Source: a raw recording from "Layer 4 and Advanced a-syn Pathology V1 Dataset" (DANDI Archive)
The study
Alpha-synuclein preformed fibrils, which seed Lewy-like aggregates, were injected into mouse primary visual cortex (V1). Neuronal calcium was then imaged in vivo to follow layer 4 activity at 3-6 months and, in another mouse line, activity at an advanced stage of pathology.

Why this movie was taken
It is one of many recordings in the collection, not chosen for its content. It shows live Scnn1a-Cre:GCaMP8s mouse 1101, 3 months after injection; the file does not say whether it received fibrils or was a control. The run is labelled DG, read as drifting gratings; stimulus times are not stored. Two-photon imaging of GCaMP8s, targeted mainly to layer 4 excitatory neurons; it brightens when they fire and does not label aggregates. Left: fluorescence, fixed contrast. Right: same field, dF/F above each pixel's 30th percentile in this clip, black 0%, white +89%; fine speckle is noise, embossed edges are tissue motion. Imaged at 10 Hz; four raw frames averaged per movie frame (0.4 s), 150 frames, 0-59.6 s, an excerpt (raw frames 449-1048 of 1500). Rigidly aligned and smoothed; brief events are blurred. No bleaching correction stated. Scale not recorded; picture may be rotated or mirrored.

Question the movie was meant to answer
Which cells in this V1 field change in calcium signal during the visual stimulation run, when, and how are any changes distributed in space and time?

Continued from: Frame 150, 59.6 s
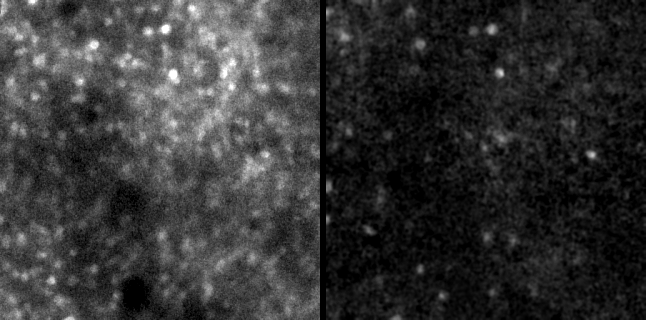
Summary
Layer 4 excitatory neurons receive thalamic visual input and share it through recurrent circuits. Spiking admits calcium, which brightens GCaMP8s; the signal falls as pumps and buffers lower calcium. Here activity was sparse and passed between neurons. One neuron beside the dark gap dominated at 0 s and stayed raised until about 25 s; a lower-group soma was active for most of the same period. Lower-group neighbours were recruited in staggered sequence at 4.0-5.6 s and 10.0-12.8 s, with upper cells active around 7-9 s. Far-edge and upper neurons responded at about 14 s, some briefly, others for seconds. The broadest recruitment, from 29.6 s, led into a field-wide activation at 34.4-36.8 s that coincided with slow tissue movement, so some late newcomers may only have moved into focus. Few cells stood out from 41.6 to 49.2 s, though low diffuse signal may have hidden some. Scattered upper and far-side neurons then rebuilt activity and turned over until 59.6 s. Diffuse signal rose and fell by up to 18% in single frames, partly in a 4 s rhythm, while the cells usually stayed in place; neuropil activity is the likeliest cause.

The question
The movie answers this partly. It shows which neurons changed and when: the gap neuron (0.0 s), upper cells near it (8.8 s), a lower-group soma (22.4 s), the upper pair and cells beyond the oval (34.4 s), and upper and far-side neurons (59.6 s). Changes were scattered, with some local clusters and staggered onsets; responses lasted from under a second to many seconds. Changes that opposed the diffuse signal or also appeared in raw fluorescence are most secure; single-frame fades during collapses, as at 8.8 s, and weak newcomers between about 29 and 40 s are ambiguous. The diffuse signal carries a 4 s cycle at nearly the same point of the run as in four other gratings recordings, so part of it is probably visually driven. The cycle explains only about a fifth of the fast diffuse change, and without grating identities no cell's tuning can be read; without treatment, nothing about pathology.

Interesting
1. Persistent firing: for about the first 24 s the gap neuron was almost always raised and one lower-group soma nearly so, while others cycled; both then fell quiet. They could be broadly tuned, spontaneously active or unhealthy with poor calcium clearance, though their later silence makes the last less likely. The persistence is fairly certain, its cause unknown. Compare their activity in darkness and across orientations, record their spikes, and check for aggregates by later histology.

2. Staggered local recruitment: lower-group neighbours (4.0-5.6 s, 10.0-12.8 s) rose in succession, with onsets 0.4 s or more apart, far longer than local synaptic delays. Shared drive that reaches each cell's threshold at a different time is more likely than a chain of excitation, but chance remains possible. I am moderately sure of these sequences and less sure of the upper relay at 34.4-37.6 s, where tissue moved. Test against shuffled onsets at full 10 Hz, then with tuning maps and holographic stimulation of single cells.

3. Field-wide diffuse rhythm: lows recur about every 4 s (8.8, 12.8, 16.8-17.2, 20.8-21.2, 24.8 s, and again near 49 and 57 s) without displacement of somata. In other V1 recordings, neuropil follows gratings more reliably than somata do [PMC5519560]. Dimming roughly in proportion to brightness argues against screen light as the main cause; arousal, laser power and blood absorption could still contribute to the larger, unlocked part. Confidence in a stimulus-locked component is moderate to high. Record grating times, pupil and running, shield the objective, and add a calcium-insensitive red marker.

